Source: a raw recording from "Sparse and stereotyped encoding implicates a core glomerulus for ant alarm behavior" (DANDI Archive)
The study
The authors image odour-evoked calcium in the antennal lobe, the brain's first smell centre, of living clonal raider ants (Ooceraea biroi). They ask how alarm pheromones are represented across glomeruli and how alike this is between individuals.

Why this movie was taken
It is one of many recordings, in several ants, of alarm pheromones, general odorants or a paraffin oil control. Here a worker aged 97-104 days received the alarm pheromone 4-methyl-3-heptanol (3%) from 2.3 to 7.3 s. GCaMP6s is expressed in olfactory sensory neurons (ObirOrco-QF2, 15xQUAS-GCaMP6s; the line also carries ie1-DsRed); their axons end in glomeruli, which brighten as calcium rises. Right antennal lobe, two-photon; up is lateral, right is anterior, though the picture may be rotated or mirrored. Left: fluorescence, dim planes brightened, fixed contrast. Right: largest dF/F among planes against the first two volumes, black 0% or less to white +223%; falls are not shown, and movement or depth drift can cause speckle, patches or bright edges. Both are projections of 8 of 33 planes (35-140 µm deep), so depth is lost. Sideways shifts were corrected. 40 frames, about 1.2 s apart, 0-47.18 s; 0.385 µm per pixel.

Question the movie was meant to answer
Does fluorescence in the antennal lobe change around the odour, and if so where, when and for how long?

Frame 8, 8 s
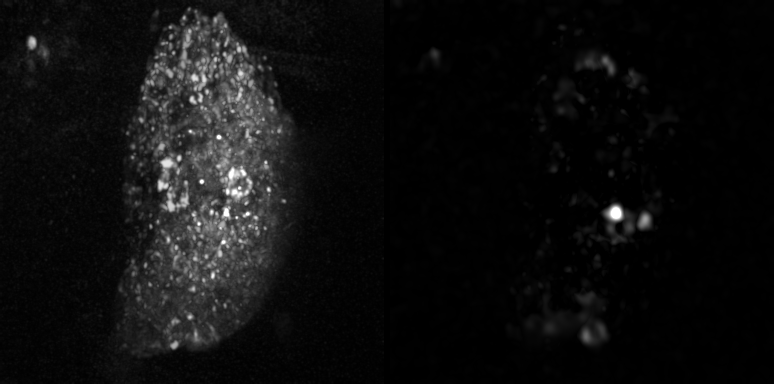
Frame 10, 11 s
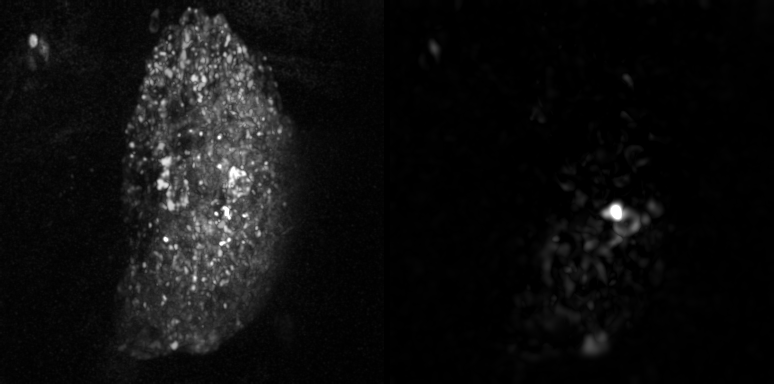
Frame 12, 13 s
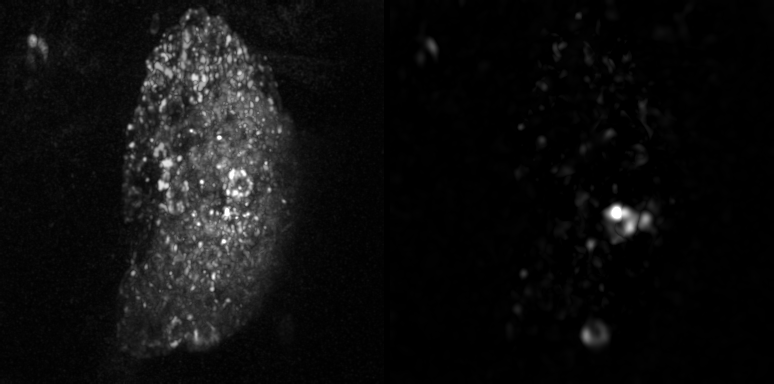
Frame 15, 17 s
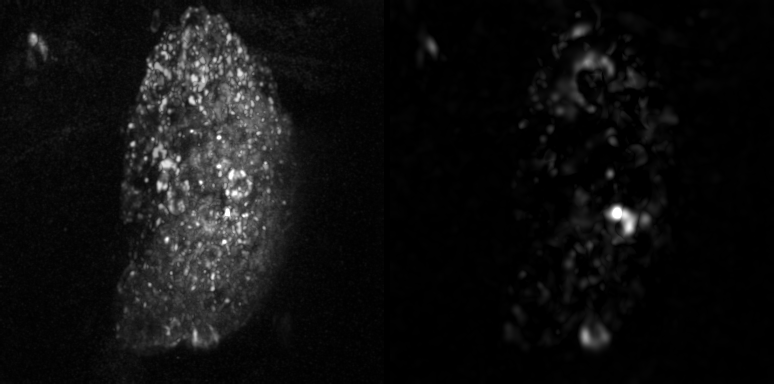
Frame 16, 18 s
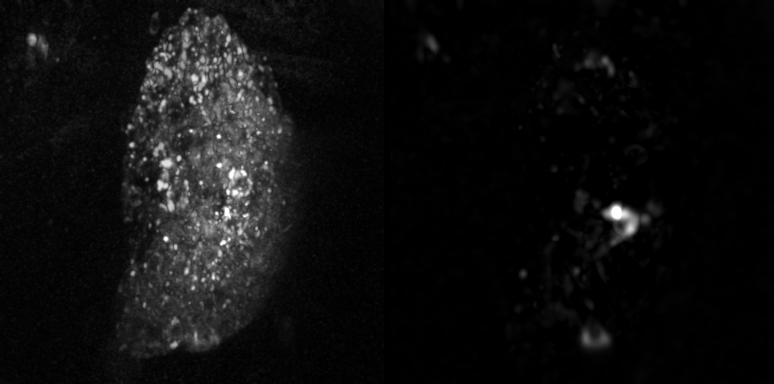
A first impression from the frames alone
Sensory-terminal calcium keeps building for 7-10 s after the pheromone ends and takes about half a minute to halve. Seen: the ring is first clear at about 8 s, just after odour offset (7.3 s). Its strong side rises to about +160% dF/F at 14-17 s and is about half that in similar tissue sections at 34-36 s. The section at 2 s resembles those at 15-17 s, when the signal was only about +30%, so depth alone does not explain the rise. Known: GCaMP6s decays over seconds or less in many neurons, so indicator decay alone is unlikely to give this course. Inference: lingering sticky odorant, sustained receptor firing, slow terminal calcium clearance or presynaptic facilitation could each extend an alarm signal well beyond the plume.

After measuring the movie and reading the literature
Slow, late response beside an alarm-pheromone spot
In one ant and one trial, a small site in the smell centre kept brightening for several seconds after a puff of alarm pheromone had probably ended and then halved over about 14-19 s; the late build-up was not seen in the one repeat, whereas slow fading is common to most responding sites.

Three tests this claim needs could not be run: an oil control, a direct odour measurement, and traces from single planes. The late build-up also failed to appear in the only same-ant, same-odour repeat (0 of 1; 0 of 12 sites across five other movies).

What is seen is a real late rise at one site in one trial. Beside the bright core, a rim is near zero until 7.3 s, reaches 45% at 8.5 s and peaks at 178% at 14.5 s. Its gain exceeds every one of 33,028 sham positions, appears in plain fluorescence and survives local depth matching: 2% at 4.8 s to 146% at 18.1 s in one set of sections, 70% at 9.7 s to 177% at 14.5 s in another.

The stated times need correction. Another spot responds by 4.8 s, above all sham positions, so odour was present then and a 5 s pulse would end near 9.8 s, or 11 s judged from the core. The rim therefore builds for about 3.5-4.7 s beyond the inferred pulse, not 7-10 s. This goes against my own first reading, which put almost all the rise inside a delayed pulse. Its half-time from peak is 14-19 s, depending on the measure; 'half a minute' counts from nominal offset.

Slow fading is common but not universal: 12 of 16 measured sites take at least 12 s from peak to half, and 4 take 3.6-8.5 s. Sites were partly selected for late transient activity, so such counts are biased upward. Lingering odour, continued receptor firing and slow calcium or indicator decay are all untested causes. In moths, sustained responses were traced mainly to odour in tubing, with some physiological remainder; prolonged receptor-axon calcium is known in flies.

Could processing have made it? Depth and display cannot make the rise alone. But the largest-of-planes projection can merge separate planes or glomeruli into a ring, keeps positive noise and so lengthens the fade, hides falls, and uses only two baseline volumes. The core is clipped, so whether it builds in the same way is unknown.

The nearest paper opened, from the same laboratory (PMC11265976), takes peaks at about 10-16 s and plots time series at 48% odour. The original paper could not be read. What is left is one late, slow site at 3% odour in one trial: real, modest and probably ordinary.

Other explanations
Contributors can overlap, so these do not sum to 100%.
1. Odour lingering in tubing or on the antenna: about 50% as a main contributor. For: most sites fade slowly; earlier reports of sustained moth responses were traced mainly to tubing. Against: 4 of 16 sites fall quickly, two of them in movies where other sites fall slowly (other4, other3). Untested here.
2. Slow terminal calcium clearance or GCaMP saturation: about 35%. For: near-exponential fall in two depth states. Against: it does not explain a rise that starts 2.5-3.7 s after neighbours.
3. Sustained receptor firing: about 30%, not separable; known after-activity in moth neurons.
4. Site-specific slow process such as presynaptic facilitation: about 8%. For: rim lags core and anterior spot at matched depth. Against: 0 of 1 repeat shows the late build-up.
5. Depth movement alone: under 5% for the rise; it does distort the late fall.
6. Blur from the clipped core: under 10%. The core is already at ceiling at 7.3 s with the rim at 5%, in a section matched to frame 10, where the rim is at 54%.
7. Mixed planes or more than one glomerulus in the projection: about 20% as a contributor to the ring shape and its delay; needs all planes.

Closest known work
Nearest: PMC11265976 (opened). Same species, line, odours and laboratory; peak taken at about 10-16 s and area to the end of the recording; says 3-hexanone responses in PG_b decline more slowly in old ants. Left as new: only that one site at 3% rose later than its neighbours in one trial, and the measured fading of 16 sites.
PMC5960692 (opened): fly receptor-axon calcium with on, off and prolonged classes; odour verified by photoionisation detector; most glomeruli return to baseline within the 20 s recording. Differs in species, indicator and odours.
PMC11449909 (opened): moth pheromone neurons; sustained responses mainly from tubing, with some residual activity up to more than 15 min. Spikes, not terminal calcium.
PMC6038709 (opened): fly calcium exchanger CALX shapes decay after receptor activation, in a dendritic setting.
PMC13733831 (opened): excerpt only, no match.

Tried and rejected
My first reading, that late odour arrival explains nearly all the late build-up: narrowed, because another spot responds by 4.8 s in the same trial. Depth as sole cause: rejected by matched frames and sham positions. Clipping at the rim: at most 1% of pixels in its box, none at the peak. Box measure in the repeat gave 37 s half-life over all frames, set aside because depth speckle dominates after about 33 s; by site it fits 7.8-15.8 s. Sites in the other movies were picked automatically for being higher at 8.5-18 s than before or at the end, which favours late, transient sites and biases counts of late peaks upward. First script failed on a missing module.

